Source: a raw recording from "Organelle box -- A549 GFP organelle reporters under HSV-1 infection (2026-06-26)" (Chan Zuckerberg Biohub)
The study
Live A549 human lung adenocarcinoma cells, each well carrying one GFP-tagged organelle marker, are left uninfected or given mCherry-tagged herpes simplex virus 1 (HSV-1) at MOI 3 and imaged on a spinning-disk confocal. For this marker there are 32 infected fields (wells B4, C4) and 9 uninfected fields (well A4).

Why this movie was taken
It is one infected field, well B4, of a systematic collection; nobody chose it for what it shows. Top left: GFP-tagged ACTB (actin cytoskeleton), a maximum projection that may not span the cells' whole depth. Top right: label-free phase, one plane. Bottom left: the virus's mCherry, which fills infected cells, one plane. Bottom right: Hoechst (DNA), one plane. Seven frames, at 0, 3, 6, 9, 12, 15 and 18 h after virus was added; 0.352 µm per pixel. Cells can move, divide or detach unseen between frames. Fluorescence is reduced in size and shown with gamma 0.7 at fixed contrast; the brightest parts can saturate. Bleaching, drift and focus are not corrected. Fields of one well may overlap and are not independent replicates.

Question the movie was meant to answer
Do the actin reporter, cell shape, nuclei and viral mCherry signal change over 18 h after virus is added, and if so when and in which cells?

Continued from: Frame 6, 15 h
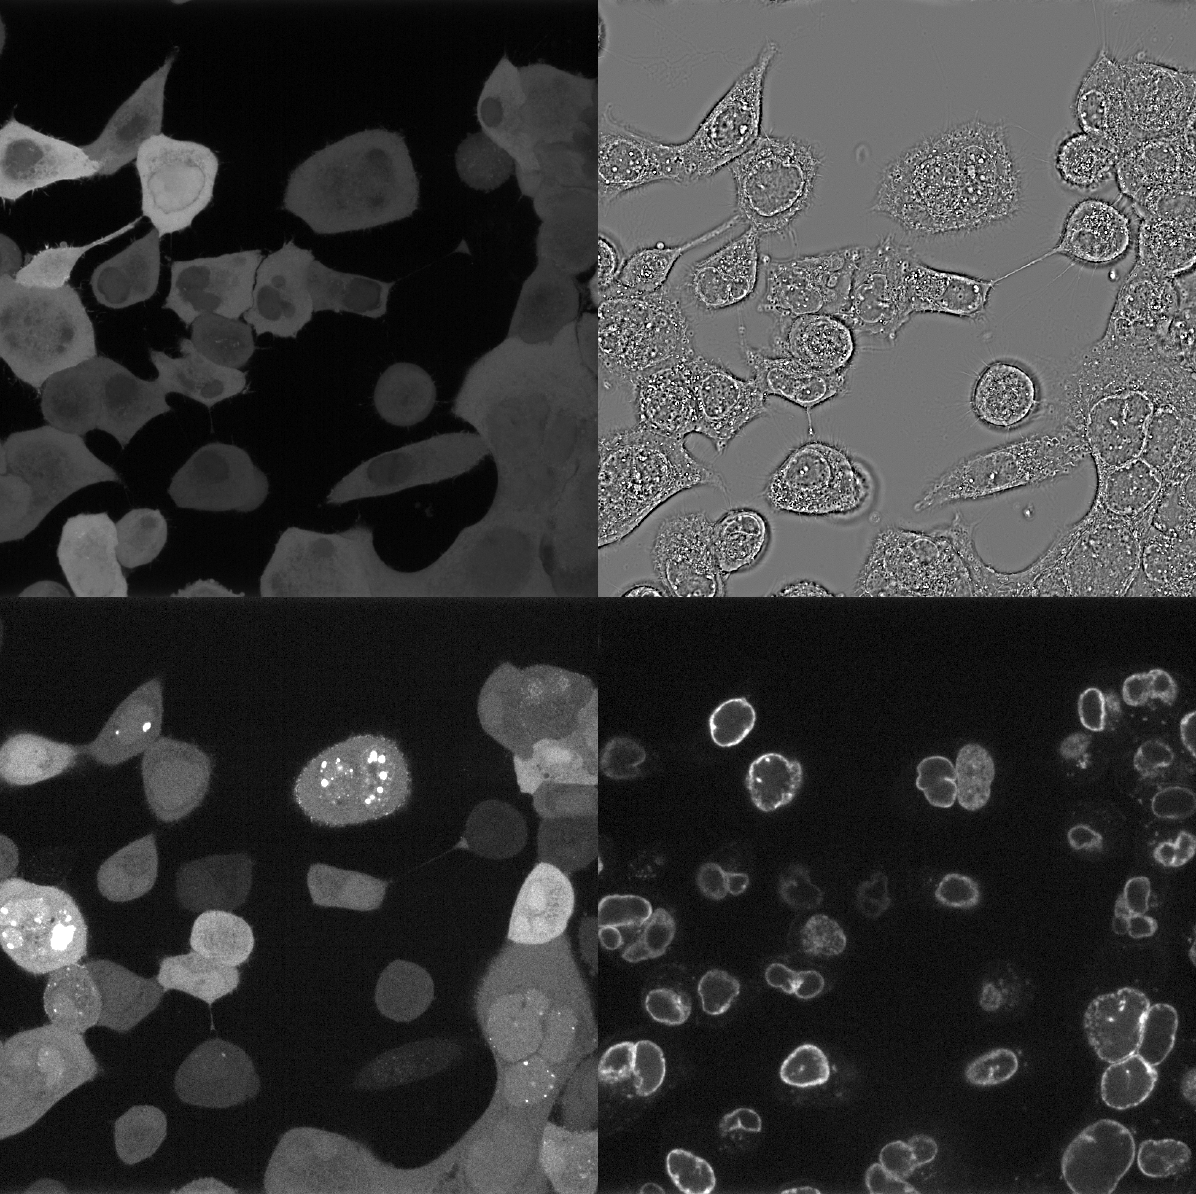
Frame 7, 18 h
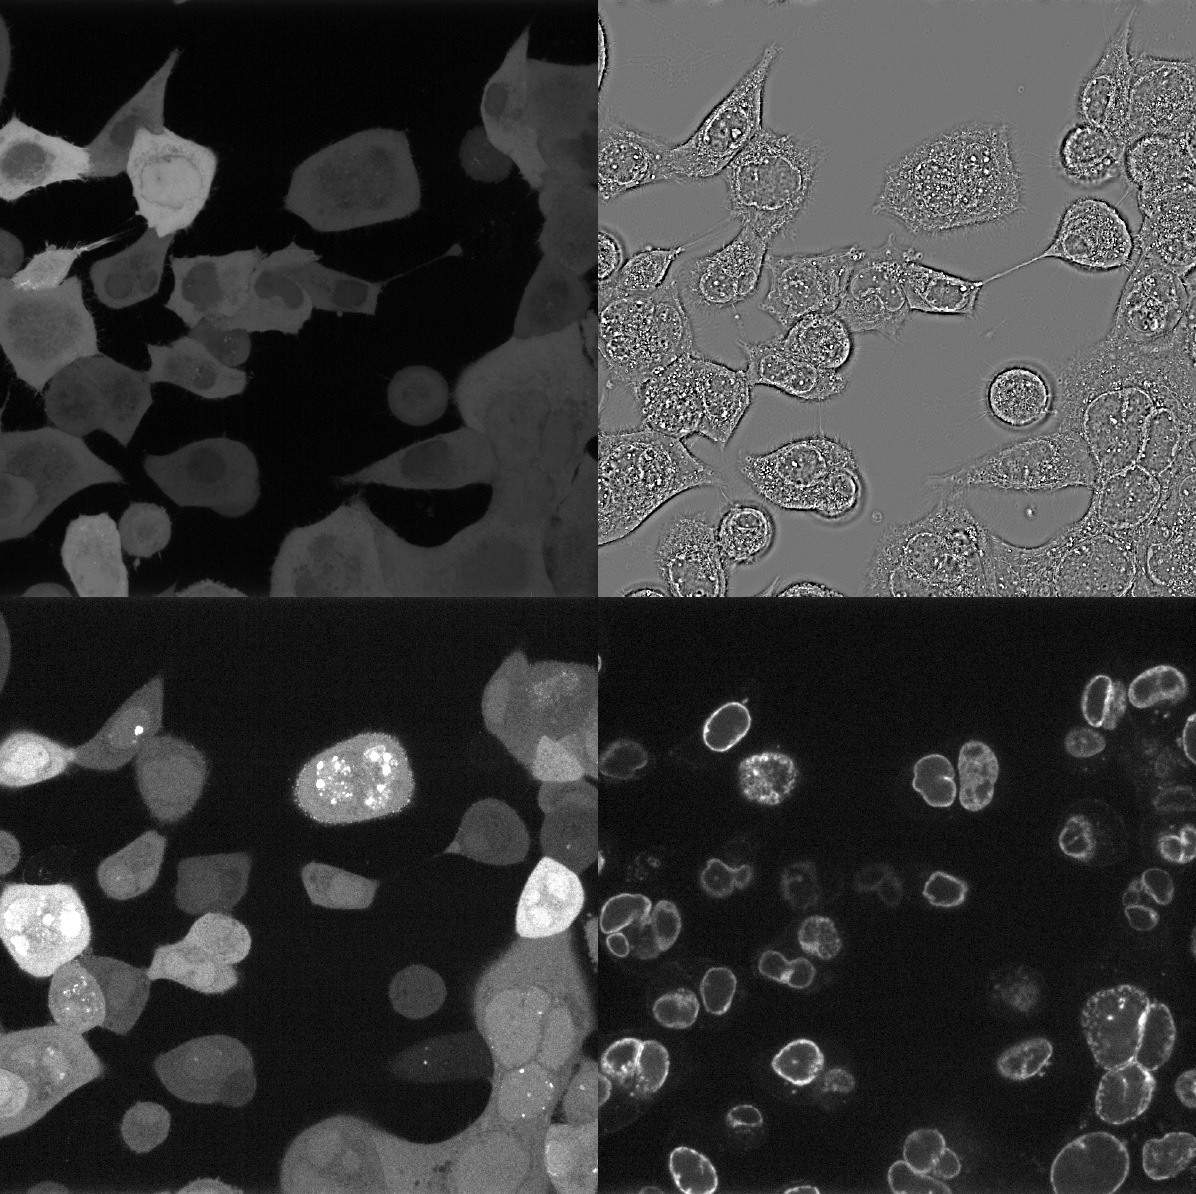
Late viral expression continues to build in some cells without collapse of the layer. mCherry rises further in the oval cell beside the multinucleate cell, including its nuclei, and in the large left cell, though both now approach saturation. In the binucleate cell, the mCherry bodies form two clusters inside its two DNA rims, supporting nuclear assemblies, although their depth is not resolved. The upper-left spindle now shows one main body instead of two, through coalescence or focus.

The multinucleate cell persists and still meets the bottom cell at a border where actin steps down and mCherry steps up, so these two have not visibly fused. Expression is not universal: one of the flat central pair still lacks mCherry, as does the actin-bright lower-left cell despite its rimmed nucleus.

Nuclei are not uniform: many keep DNA rims, while the actin-bright upper-left cell's DNA now looks clumped. That cell has spread angularly, and the lower central cell has elongated, whereas one disc stays round. Actin shows no new stress fibres. Over 18 h, reporter and nuclear changes progress more consistently than shape. Three uninfected fields gain no mCherry, develop no widespread DNA rims and keep filling in, to 78–89% cover against 47% here, so these changes accompany infection.

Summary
A549 cells hold their shape through a dynamic actin cortex and adhesions, while HSV-1 uses their nuclei for gene expression and genome replication. At 0 h most cells were spread, some blebbed, and none carried detectable mCherry. By 3 h some cells contracted while a blebbing pair re-spread, and by 6 h many had become discs or spindles: cell cover fell from 58% at 3 h to 39% at 9 h. Viral mCherry was first detected at 6 h in six or seven cells, spread to well over a dozen by 9 h and occupied most cells by 15 h, with late responders still faint. DNA rims around dark interiors marked about a quarter to a third of measurable nuclei at 6–9 h and over 80% from 12 h, probably because unlabelled replication compartments displaced chromatin. A large multinucleate cell stood out by 9 h and its nuclei enlarged, suggesting fusion; it later met the bottom cell but kept a border with it. Bright mCherry bodies grew inside nuclei of a few cells from 9 to 18 h. Some contracted cells re-spread and the multinucleate cell widened, bringing cover back to 47%, without general collapse. No clear mitotic plate was seen after 0 h.

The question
Largely answered. mCherry rises from 6 h, asynchronously, though one cell of the flat central pair and an actin-bright lower-left cell still lack clear signal at 18 h; the latter has a rimmed nucleus, so reporter-negative does not mean unaffected. Nuclear rims become widespread at 12 h. Shape changes at 3–6 h, mostly before detectable mCherry, is partly reversible and does not track reporter cell by cell. Actin shows no new stress fibres, but loses its contrast against nuclei: the typical nuclear-to-cytoplasmic ratio goes from 0.58 to 0.77 at 3 h and 0.96 at 9 h, then about 0.8–0.85. Projection and saturation may hide finer changes. The 0, 6, 9 and 12 h frames show this best. Three uninfected fields, all from one well, keep spreading and dividing, stay mCherry-negative, have rims in at most 9% of nuclei and keep an actin ratio of 0.50–0.63. Two other infected fields, one from each infected well, repeat the retraction, rims and actin change, but show little or no re-spreading. The changes therefore accompany infection.

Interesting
1. Contraction precedes most mCherry and is absent from uninfected fields. This could reflect virus entry, early viral genes or components of the inoculum. The pattern is clear, but its cause is not. Mock-inoculated and UV-inactivated-virus wells, imaged every few minutes, would separate these.

2. In the binucleate and large left cells, fine mCherry puncta at 9 h give way to a few bright bodies, mostly inside the DNA rims. These could be coalescing viral assemblies or protein aggregates. Growth and a largely nuclear position are fairly certain; coalescence is not. Z-stacks with a nuclear-envelope marker, ICP8 and capsid staining, and photobleaching would test this.

3. Nuclei lose their dark appearance in the actin channel. Rounded cells overlying their nuclei in projection explain part of it, but the flat multinucleate cell changes too, from about 0.8 at 9 h to 0.94–1.03 at 18 h, while the flat, low-reporter central pair keeps dark nuclei. Actin may enter enlarged nuclei. My confidence is low to moderate. Optical sections, nuclear-actin probes and a size-graded leakage assay would help; mixing differently labelled cells would test fusion.

